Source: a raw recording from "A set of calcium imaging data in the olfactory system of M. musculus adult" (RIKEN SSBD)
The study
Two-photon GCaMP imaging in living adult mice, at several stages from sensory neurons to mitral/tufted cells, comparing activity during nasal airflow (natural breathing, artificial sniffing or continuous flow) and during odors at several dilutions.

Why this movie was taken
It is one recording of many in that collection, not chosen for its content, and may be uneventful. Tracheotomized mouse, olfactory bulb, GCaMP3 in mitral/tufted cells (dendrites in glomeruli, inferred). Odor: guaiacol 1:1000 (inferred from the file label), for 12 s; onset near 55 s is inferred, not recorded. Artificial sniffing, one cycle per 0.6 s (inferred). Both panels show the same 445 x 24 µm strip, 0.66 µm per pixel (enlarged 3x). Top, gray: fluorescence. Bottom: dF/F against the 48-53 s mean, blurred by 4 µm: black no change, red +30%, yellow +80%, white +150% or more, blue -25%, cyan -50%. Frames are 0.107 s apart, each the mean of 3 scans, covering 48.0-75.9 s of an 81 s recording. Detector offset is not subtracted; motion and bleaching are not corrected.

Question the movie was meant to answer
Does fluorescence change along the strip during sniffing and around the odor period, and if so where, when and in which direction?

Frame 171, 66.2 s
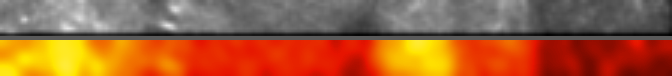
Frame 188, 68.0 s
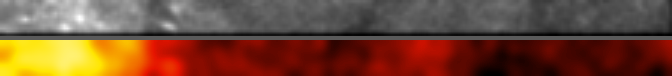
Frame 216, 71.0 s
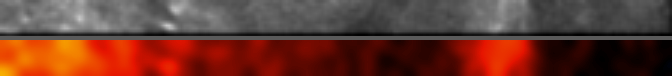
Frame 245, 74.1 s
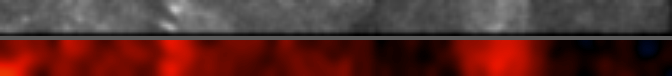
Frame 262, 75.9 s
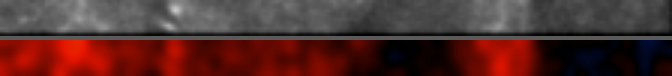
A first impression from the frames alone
A late territory reaches its maximum after the main responders have shut off, then relaxes over several seconds. Frames: this tissue is near 60% for much of the odor, climbs to 70-80% by 66 s, and is highest at about 68.0-68.6 s, when the strip beyond the spots has mostly fallen to about 20% or less. It then fades from about 83% to 44% by 71 s and to about 18% by 74 s, much slower than the fall of the odor-dominant glomerulus, so GCaMP3 decay alone cannot set the time course. Inference: persistent firing or intraglomerular self-excitation, release from inhibition when neighbours stop, or receptor neurons that guaiacol leaves slowly. Such off-going drive beside promptly ending glomeruli is not explained by the background.

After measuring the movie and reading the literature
A slow smell territory peaks as odor ends
In four of four recordings of one field, a patch of mouse olfactory bulb brightens slowly during a 12-second guaiacol odor, is brightest within about half a second of its end, and takes seconds to fade while a nearby patch switches off within about half a second.

What could not be tested comes first. The movies have no receptor-terminal signal, drug, varied odor duration or red reference, so the cause of this response is open. All four recordings are of one field with one odor.

What is seen holds in 4 of 4. The left patch responds at odor onset, climbs from 0.69-0.85 to about 1.0-1.1 dF/F during the 12 s odor while the dominant glomerulus adapts, and then takes 2.35-4.06 s to halve. The dominant glomerulus falls from half to a quarter of its odor level in 0.32-0.43 s.

The first reader's title needs narrowing. The maximum falls after the dominant glomerulus's half-fall in 2 of 4 recordings and before it in 2, always within about 0.45 s. A separate jump at offset is not established: the first sniff after offset exceeds the one before it in only 2 of 4, although it exceeds the mean of the preceding five in all four.

Processing is an unlikely origin. Three-scan averaging and the 0.6 s smoothing can move a peak by a few tenths of a second, so the order of peak and offset is not resolved, but they cannot make a 12 s ramp or a multi-second fade. Removing the gamma or the smoothing leaves the peak near offset. The excerpt ends at 75.9 s, before full recovery. Shifts are at most one pixel. Bleaching would lower the signal.

Passive indicator decay is unlikely. The two halves of the patch share slow fluctuations after offset (r 0.80-0.87), with re-rises of 0.05-0.09 against 0.012-0.035 in two control regions. Against this, two trials correlate partly with another region (0.35, 0.48), and calcium clearance in the patch was not measured.

I favour slowly facilitating, persistent excitation of a weakly or slowly driven glomerulus, about 60%. Receptor neurons that guaiacol leaves slowly would look the same. Release from inhibition is weaker as a main cause because most of the rise precedes offset.

The nearest paper opened, PMC8059884, already describes slow facilitating glutamate input and prolonged returns after offset; PMC4219419 describes slow, late mitral responses to 15 s odors. What remains is sniff timing: late by 109-214 ms in 16 of 16 odor blocks, and near antiphase just after odor in 4 of 4. That signal is small, fades to 0.003 and 0.012 in two trials, and its pre-odor reference may be scattered light. The probable source paper, on phase coding, could not be opened, so I hold this as a lead.

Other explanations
A) Release from lateral inhibition when neighbours stop: about 12% as main cause. For: small excess over the ramp in 4/4 (over 2 sd in 2/4); near-antiphase sniff signal in the first seconds after odor. Against: most of the rise precedes offset; first sniff after offset exceeds the preceding one in only 2/4; maximum precedes the neighbour's half-fall in 2/4. Release as neighbours adapt during the odor is not excluded.
B) Slow loss of guaiacol from these receptor neurons or from mucus or tubing seen by a more sensitive receptor: about 16% as a purely peripheral cause; overlaps the best reading and untested. Against a general residue: 255-295 um falls from about 0.7-0.8 to 0.3 or less within about 0.6 s.
C) Passive slow calcium clearance: about 8%. Against: shared patch-specific fluctuations and re-rises of 0.05-0.09 after offset. The fast within-sniff falls cited earlier do not count: frame-difference noise before odor is already 0.38-0.43 per s.
D) Motion, focus, saturation, bleaching, blood flow: about 4%. Against: shifts at most 0.66 um, stable pattern, local edge, sniff-locked component. Blood flow cannot be excluded without a red marker.
E) Scattered or out-of-focus light from neighbours: can contribute early in the odor and to the pre-odor sniff signal, not to the late peak, when neighbours are low.

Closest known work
Nearest: PMC8059884 (passages read): glutamate imaging onto mitral/tufted dendrites; slow facilitating rises, prolonged increases returning slowly after offset, slow rises in weakly responsive glomeruli at higher concentration, glutamate and calcium patterns highly correlated. Same kind of response; differs in indicator, odors and shorter odor; no phase reversal in the passages read.
PMC4219419 (passages read): 15 s odors; mitral cells with slow rise and slow decay, persistent increase, delayed maxima, occasional off responses; tufted cells adapt fast. Same slow course; single cells.
PMC8578712 (passages read): glutamate-receptor block reduced adaptation or enhanced facilitation.
PMC6597857 (passages read): mitral excitation outlasting receptor input, argued not to be disinhibition; single inhalations.
PMC3578271 (passages read): true OFF responses in juxtaglomerular cells (3%) and glomeruli (2%), tested by varying odor duration; this patch responds at onset.
PMC6397952 decrement responses, PMC7378796 sniff locking: passages read.
Not opened: Patterson, Lagier and Carleton 2013 (odor afterimage) and Matsumoto 2009 (persistent discharge), seen as references in a check.
Left as new: only the shift of one territory's sniff phase before, during and after odor, and that may be in the unread source paper.

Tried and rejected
Pure OFF rebound: rejected, the patch responds at onset and ramps in 4/4. Extra step at offset: not established. Offset-locked versus onset-locked maximum: not separable, odor duration is constant. Motion, focus, saturation: rejected as cause (a check failed). Gamma and smoothing: ramp and peak timing persist without either correction. Within-sniff fall rate as evidence against slow clearance: withdrawn, inflated by noise. Exponential fits: not used.

